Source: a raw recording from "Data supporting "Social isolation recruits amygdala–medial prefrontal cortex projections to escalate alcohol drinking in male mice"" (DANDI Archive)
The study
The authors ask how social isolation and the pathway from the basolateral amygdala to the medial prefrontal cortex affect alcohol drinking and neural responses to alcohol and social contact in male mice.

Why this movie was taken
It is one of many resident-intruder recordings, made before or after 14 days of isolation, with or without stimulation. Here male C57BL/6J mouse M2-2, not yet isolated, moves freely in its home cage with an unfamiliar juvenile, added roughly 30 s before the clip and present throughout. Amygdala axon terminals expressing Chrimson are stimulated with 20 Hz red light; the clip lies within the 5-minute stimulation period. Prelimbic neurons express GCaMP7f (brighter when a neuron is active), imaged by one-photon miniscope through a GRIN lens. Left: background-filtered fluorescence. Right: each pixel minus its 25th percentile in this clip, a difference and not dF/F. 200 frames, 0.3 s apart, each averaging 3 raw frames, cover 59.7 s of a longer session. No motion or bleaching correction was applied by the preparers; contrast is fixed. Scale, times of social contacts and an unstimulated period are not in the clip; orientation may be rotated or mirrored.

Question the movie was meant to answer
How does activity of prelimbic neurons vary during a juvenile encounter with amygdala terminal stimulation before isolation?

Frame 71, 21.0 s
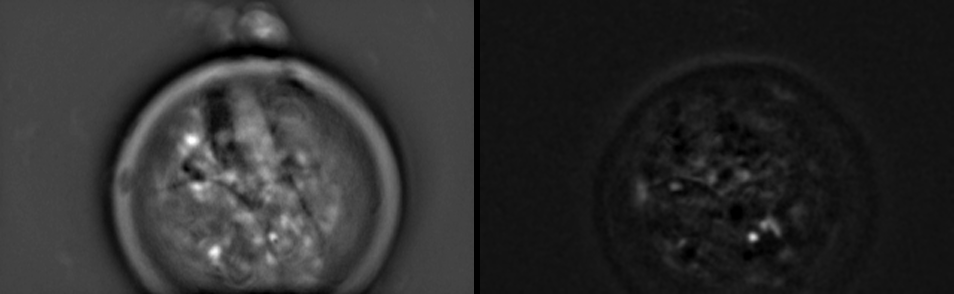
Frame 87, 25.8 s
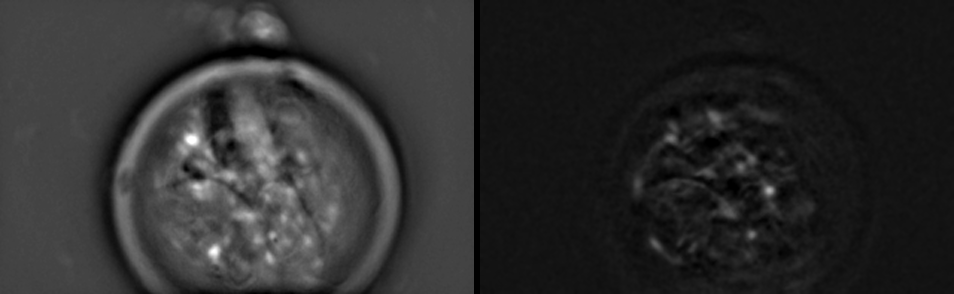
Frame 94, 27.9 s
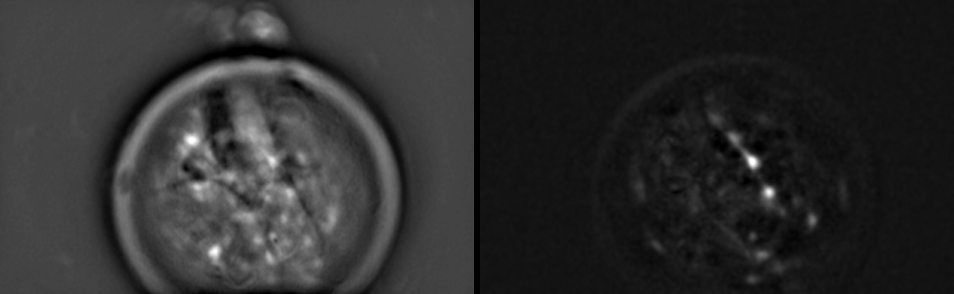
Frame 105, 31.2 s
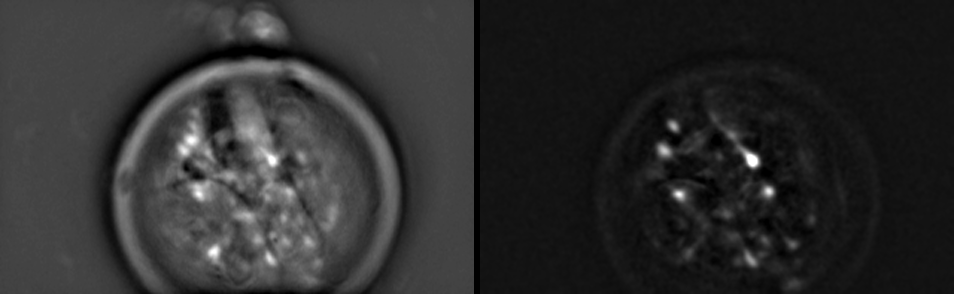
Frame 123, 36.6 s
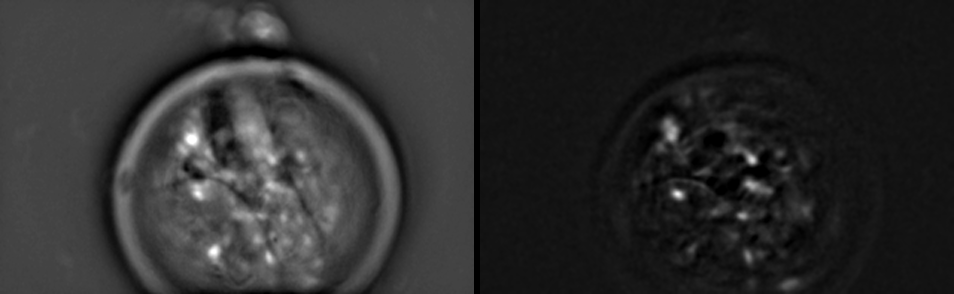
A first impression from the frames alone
Calcium signal appears at the far end of a process before the soma it leads to reaches its peak. Seen: the far source is already clear at 25.5 s, when the soma site is only faint. The soma and the line joining them are distinct at 27.0 s. The mid-line swelling is strong at 27.9 to 28.8 s, and the soma peaks near 31 to 32 s, after the far source has faded. The notes treat the far source and the swelling as separate cells. Inference: the order could instead be distal dendritic calcium events preceding sustained somatic firing in one pyramidal cell. It could also be three cells lying along a vessel and recruited in turn. Established: dendrites can generate local calcium spikes, but one-photon light cannot assign compartments reliably.

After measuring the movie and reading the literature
Spot brightens before a neuron; link remains unproven
In one of two firing bouts of one nerve cell, a spot beyond the cell's visible fibre clearly brightened one to two and a half seconds before the cell did, but a single such event cannot show whether the spot is the cell's own branch or, more likely, a separate source.

The decisive tests, a z-stack through the lens and many bouts at the raw frame rate, could not be run. This is one soma with two bouts, so I can describe an order but not assign compartments.

Seen: in the first bout the far spot reaches 10 % of its peak at frames 77-79 and peaks at frame 88 (26.1 s), while the soma starts at frames 84-85 and peaks near 31 s. The spot is composite. Its compact part, separated by fitting, still leads by 0.9-1.8 s, the undivided spot by up to 2.4 s. The soma centre is clipped at intervals between frames 97 and 197, but its onsets precede this and hold in unclipped pixels. The swelling rises at frames 89-90, after the soma, so a relay from spot to swelling to soma is not what happened.

The second bout speaks against a fixed distal trigger. The soma is equally bright in unclipped pixels, yet the compact spot reaches about 26 % and the swelling about a quarter to a third of their first values. It is not clean, however: a weak spot rise begins anywhere between frames 168 and 180 by threshold, against 174 for the soma, and the spot and swelling fading together would also fit attenuation along one dendrite.

Other results against my reading: a faint ridge, a few levels above its flanks, joins spot and soma, correcting my earlier statement that the gap was dark; a line also runs through and past the spot. A random 30-degree sector holds a leading source only 17 % of the time. In this movie all 16 large events have a leading neighbour, against 13.5 by shifted timing (p=0.055); over four movies it is 118 of 124 against 114.1 (p=0.125). Leads are thus common and not significantly above chance, but a small excess remains possible.

Averaging three raw frames blurs onsets by at most about 0.3 s, less than the lead. A tissue shift at frames 86-88 could have sharpened the spot, but the ramp precedes it. The background filter can lower signal beside bright sources, so the weak link cannot be sized. The excerpt hides how often either source fires.

Inference: separate sources recruited close together, about 60 %; a dendrite of this cell, about 18 %; neuropil, about 15 %; artefact, about 7 %. Cause, including stimulation and social contact, is untested.

The nearest paper opened, PMC6338468, reports neuropil leading somata by about 2 s in striatum. Two-photon work finds dendritic events usually paired with somatic ones. The passages read of the source paper do not report this event. What is left as new is a single unresolved event.

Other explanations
1. F is S's distal dendrite and its calcium rises first. About 18 %. For: the faint ridge and collinearity; F leads in 1 of 2 bouts; a weak F rise may begin before S in bout 2 at low thresholds. Against: M, between the two, rises after S; F's main signal is small in bout 2; a lead of 0.9-2.4 s is long for spread within a cell (established knowledge). Literature is mixed: 98.6 % of dendritic events had a somatic partner in one V1 study, but it cites 83.9 % in a GCaMP6f study, leaving room for unpaired events. Pairing is not the same as order.

2. Neuropil or local input near F leads S. About 15 %. For: the early F signal is diffuse; a neuropil lead of about 2 s is published in striatum. Against: F becomes compact at frames 87-89.

3. Tissue motion, focus, clipping, filtering or frame averaging makes the order. About 7 %. A local shift at frames 86-88 coincides with F's sharpening. Against: the ramp precedes and outlasts the shift. My sharpness check is dominated by fixed structure and cannot exclude a focal change in tissue.

4. Sources lined up along a vessel: a bright strip and dark lines run nearby. Compatible with the best explanation, untested.

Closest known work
PMC6338468 (opened at passages), the nearest: microendoscope calcium imaging in striatal cholinergic cells, neuropil rising about 2 s before somatic events, averaged over 44 soma-annulus pairs. Same: a non-somatic one-photon signal leads a soma at a similar lag. Differs: region, cell type, an annulus rather than a spot along a process, and attribution to the collective network.

PMC6974354 (opened at passages): two-photon soma, trunk and tuft calcium in awake V1 layer 5. Same: dendrite-soma relation. Differs: single cells traced; 98.6 % of dendritic events paired with somatic ones (83.9 % in the GCaMP6f study it cites); overlap and motion named as causes of false local events.

PMC5871355 (opened at passages): CNMF-E; spatial overlap is intrinsic to microendoscope data.

PMC13633117 (opened): source study, no compartment or order analysis in the passages read.

PMC13277889 (search result only, not opened): tuft spikes in premotor cortex.

Left as new: only one unresolved spot-before-soma event in prelimbic cortex.

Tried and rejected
My first claim that the F-M stretch is dark: withdrawn after off-axis and all-direction controls. My first claim that saturation affects nothing: S is clipped in frames within 97-197, so its height and plateau were re-measured from unclipped pixels. My first claim that F is almost silent in bout 2: narrowed to about a quarter of its compact part. My first '0 of 1 repeats': changed to ambiguous. 'No more than chance': narrowed to not significantly more, with p=0.055 in this movie. Whole-image registration follows the fixed lens ring. Peak order misleads because S rises for longer. Same-mouse post-isolation registration was unreliable. The sharpness measure did not vary (15340-15361) but reflects fixed structure and I found no positive case for it, so it is not used.

